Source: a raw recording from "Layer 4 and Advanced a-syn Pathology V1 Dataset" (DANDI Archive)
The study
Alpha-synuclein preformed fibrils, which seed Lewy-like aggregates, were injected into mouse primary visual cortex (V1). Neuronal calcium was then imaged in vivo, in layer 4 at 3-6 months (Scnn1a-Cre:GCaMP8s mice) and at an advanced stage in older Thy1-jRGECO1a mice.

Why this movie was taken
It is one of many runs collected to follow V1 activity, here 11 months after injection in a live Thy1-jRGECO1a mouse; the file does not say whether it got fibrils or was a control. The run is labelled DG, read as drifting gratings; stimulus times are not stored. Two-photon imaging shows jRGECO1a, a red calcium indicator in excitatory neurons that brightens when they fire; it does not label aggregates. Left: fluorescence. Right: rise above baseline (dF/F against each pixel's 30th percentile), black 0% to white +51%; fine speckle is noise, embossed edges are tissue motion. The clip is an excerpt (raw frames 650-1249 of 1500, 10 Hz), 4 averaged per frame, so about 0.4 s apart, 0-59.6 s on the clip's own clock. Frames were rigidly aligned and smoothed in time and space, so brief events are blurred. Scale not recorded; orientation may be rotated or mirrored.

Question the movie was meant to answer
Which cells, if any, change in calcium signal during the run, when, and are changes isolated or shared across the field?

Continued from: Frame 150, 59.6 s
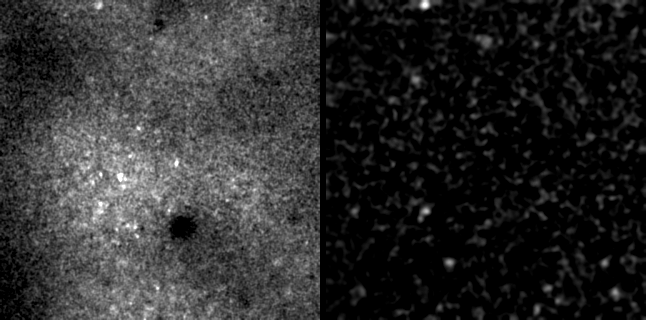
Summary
Excitatory neurons of V1 report spiking through jRGECO1a: calcium enters, the indicator brightens, and the signal fades as calcium is cleared. Over 59.6 s, firing stayed sparse and passed between small subsets. Four strong cells at 0.0 s declined at different times by 2.4 s. Local groups rose together at 9.6-10.4 s, 38.0-38.8 s, 46.4-46.8 s, 48.4-48.8 s and 51.6-52.4 s, probably through shared input. One cell among the persistent puncta was intense at 27.6-28.8 s and back at baseline by 30.4 s. Another, opposite the puncta, stayed raised from 37.6 s to about 41.6 s.

Neuropil rose and fell across the whole field, from about 7% below baseline at 15.6 s to 10% above at 38.4 s, with other lows near 3.2, 19.6, 40.0, 43.6, 47.6 and 53.2 s. Its rises tended to return every 4 s. Cell bodies, puncta and vessel kept their pattern through the lows, so shared neuropil calcium explains them better than axial movement. One small, lasting focal shift did occur, at about 35-37 s. Neither a trend nor an effect of alpha-synuclein can be read from this excerpt.

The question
The movie answers much of it. About a hundred soma-sized sources change at some time, mostly for one to a few seconds and in small subsets. The most regular is the cell at the outer margin of the puncta-rich region, which rises near 2 s and then about every 4 s to the end, weakly near 26 s. About a quarter of the sources repeat more strongly at 4 s than at any other period tested. All four grating runs examined share this period and two spontaneous runs do not, so these cells are probably visually driven, although stimulus times are not stored.

Field-wide changes are real and probably neuronal. They are not all visual, because swings of similar size occur in a spontaneous run from the same mouse. Some cells act alone: at 40.0 s two widely separated ones stand out against the low. Without treatment, no cell can be called disease-affected.

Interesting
1. The margin cell answers nearly every 4 s cycle, whereas most cells join only some. If direction changed from cycle to cycle, that cell would be broadly tuned and the others selective. Confidence is high for the rhythm, moderate for a visual cause, low for tuning. Gratings with logged times and directions would decide.

2. One cell fires repeatedly (0.0, 1.6, 10.4, 27.6 s) beside a body that is always bright but nearly flat. The steady body may be indicator stored in lysosomes, reported for jRGECO1a in mouse V1 (PMC4846379), or lipofuscin. The contrast is certain, its cause is not. Spectral imaging, then lysosomal and aggregate staining of the same tissue, would separate these.

3. The neuropil falls below baseline after several shared rises (15.6, 40.0, 47.6 s). Withdrawn input or recruited inhibition could do this, and changing blood absorption could add to it, although the bright puncta dim less than their surroundings. Confidence is moderate that calcium falls, low for the mechanism. Interneuron imaging with a calcium-independent marker would test it.

